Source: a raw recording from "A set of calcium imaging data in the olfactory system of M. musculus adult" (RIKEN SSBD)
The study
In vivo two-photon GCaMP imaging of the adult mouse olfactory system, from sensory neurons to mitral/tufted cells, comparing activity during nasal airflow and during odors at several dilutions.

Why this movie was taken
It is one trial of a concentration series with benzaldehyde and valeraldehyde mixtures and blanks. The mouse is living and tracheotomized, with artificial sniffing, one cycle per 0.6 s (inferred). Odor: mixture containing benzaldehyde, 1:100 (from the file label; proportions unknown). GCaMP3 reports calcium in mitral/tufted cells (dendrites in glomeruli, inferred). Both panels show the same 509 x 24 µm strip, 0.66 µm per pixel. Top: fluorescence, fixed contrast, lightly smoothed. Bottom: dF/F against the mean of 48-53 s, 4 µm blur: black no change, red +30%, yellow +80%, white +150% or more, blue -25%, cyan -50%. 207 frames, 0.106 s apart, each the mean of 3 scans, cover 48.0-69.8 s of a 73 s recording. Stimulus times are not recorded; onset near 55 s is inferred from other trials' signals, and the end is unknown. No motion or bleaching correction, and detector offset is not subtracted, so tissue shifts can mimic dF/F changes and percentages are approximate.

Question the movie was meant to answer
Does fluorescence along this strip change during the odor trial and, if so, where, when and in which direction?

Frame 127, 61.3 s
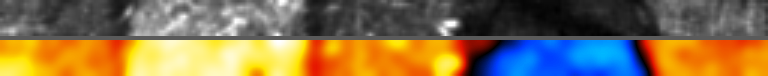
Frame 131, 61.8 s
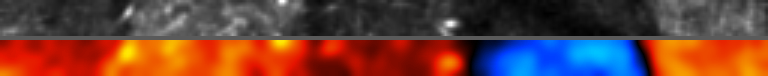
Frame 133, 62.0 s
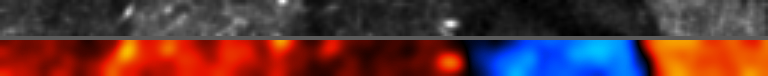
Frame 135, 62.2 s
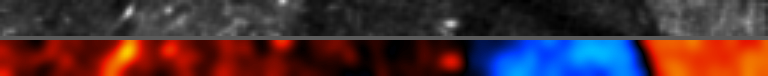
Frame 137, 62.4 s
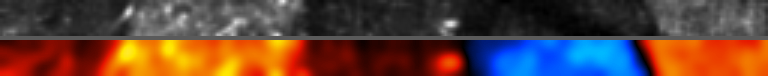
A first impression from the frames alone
Strong and weak sniff responses alternate, starting as the main response ends. Seen and in the notes: the last full rise at 61.2 s is followed by a missed sniff, a burst to about +75% at 62.5 s, a smaller peak at 63.1 s, about +60% at 63.7 s and weaker peaks on the sniffs between. Larger rises keep falling on alternate sniffs until about 67.4 s, then the rises become similar. The missed sniff may therefore be the first weak beat. Inference: fading input may bring the tufts near threshold, where refractoriness or inhibition after one burst blunts the next, a period-doubling behavior. One sniff is about 5.66 frames, so simple sampling aliasing would tend to repeat over three sniffs rather than two.

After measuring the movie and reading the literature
After one odor trial, sniff responses alternated
In one of five recordings, one patch of a mouse's olfactory bulb answered regular artificial sniffs strongly and weakly in turn for about five seconds after a strong odor response ended, fading to equal responses, and the cause is unknown.

The test that matters most could not be run: there is no repeat of this trial, and no sniff, valve or odor trace. The pattern is therefore one event in one mouse, and its cause is open.

Mitral and tufted cells answer each sniff, and their dendrites in one glomerulus share one receptor type's input. The sniffs here are artificial and regular, about one every 0.6 s. In the broad patch, probably one glomerulus, responses after the odor plateau run 0.93, 0.29, 0.70, 0.27, 0.53, 0.30, 0.40, 0.24, 0.37, 0.27, 0.31, 0.25. All 11 steps change sign (random order p=0.011), the last three barely above noise. Other windows and an area measure agree. The alternating part decays over about 3.9 sniffs, so this is a damped alternation, not sustained period doubling.

It is not confined to the patch. A bright spot about 100 um beyond it alternates in phase (p=0.0055). The left patch clearly does not alternate; the right and central patches show nothing significant but could hide a weak version.

Much speaks against a general property. None of the four other movies has sustained alternation in this patch, including valeraldehyde 1:100 with a similarly large response. After correction for 25 tests, p is 0.14. Two of four movies, one of them the blank, start with a large then a small sniff at the same time, so the end of the valve period may deliver a kick without odor. The spot's alternation reverses sign in benzaldehyde 1:8100.

Could processing have made it? Each movie frame averages three scans; simulation gives a three-sniff pattern instead. Motion at half the sniff rate is 0.017 px and removing it changes little; clipping is negligible. Only this strip and 48.0-69.8 s were available; excerpting cannot create alternation, but choosing this episode after viewing inflates its significance.

Two explanations are nearly level. Each large response may suppress the next, through inhibition, transmitter depletion or receptor adaptation. Or residual odor or returning air may reach the nose unevenly and be seen only by sensitive inputs. Nothing here separates them.

The source paper was not readable; the record has no text. The nearest paper opened, PMC8059884, shows facilitating, adapting and suppressive changes over successive inhalations. Alternation after the odor response is what remains unreported in what I could search. Repeats with sniff pressure and odor recorded, sensory terminals imaged and sniff interval varied would decide.

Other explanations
1) Uneven delivery (residual odor or valve-return air on alternate sniffs), seen by the most sensitive inputs (35%). For: high-low pair at the same time in the blank; distant spot in phase; right and central patches do not exclude a weak shared alternation. Against: left patch excludes one of 6% or more, though it is recovering from suppression and may be insensitive. 2) Chance order of fading, variable responses (18%): p=0.006, but 0.14 after correction for 25 tests and chosen after viewing. 3) Beat with the mouse's own breathing or another rhythm (5%): no other comparable spectral peak up to 4.7 Hz; folded frequencies not excluded. 4) Sampling, motion, clipping (2%): checks. 5) Indicator nonlinearity alone (under 1%, inference).

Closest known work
Nearest opened: PMC8059884 (passages): with artificial inhalation, successive inhalations give facilitating, adapting or suppressive glutamate signals onto mitral/tufted dendrites, varying with glomerulus, odor and dose. Same: sniff-history effects in the glomerulus. Left as new: strong-weak alternation after the odor response; none in the passages read. PMC6397952 (passages opened): responses depend on concentration change from the previous sniff; differs: stimulus history, no alternation. PMC3610170 (passages opened): glomerular signals modelled as summed sniff transients with amplitude depending on sniff number; offset sniff bursts can mimic offset responses, which warns against reading this without a sniff trace. PMC7378796 (passage opened): mentions nonlinear frequency filtering of bulb output; no hit for alternate or skipped cycles. PMC6597857 (passage opened): single inhalations at 0.25 Hz, chosen for minimal adaptation. PMC5179112 (abstract only): respiration-linked excitation then inhibition. PMC7406285: could not be opened.

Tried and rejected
Three-scan averaging as a cause: simulation of identical responses gives a three-sniff cycle, alternation index at most 0.0024. Motion: half-frequency amplitude within controls, regression leaves 0.134 of 0.146. Repeated frames, clipping. Whole-field alternation: excluded for the left patch only; right and central not powered to exclude a weak one. Constant property of the patch: pre-odor alternation p=0.026 but only 0.025 in size; none during odor. Negative lag-1 correlations in short windows discounted, because detrending biases them. Spot as a consistent second site: same sign in valeraldehyde 1:100 (p=0.050) and blank (p=0.049) but opposite in benzaldehyde 1:8100 (p=0.0145), so not consistent.

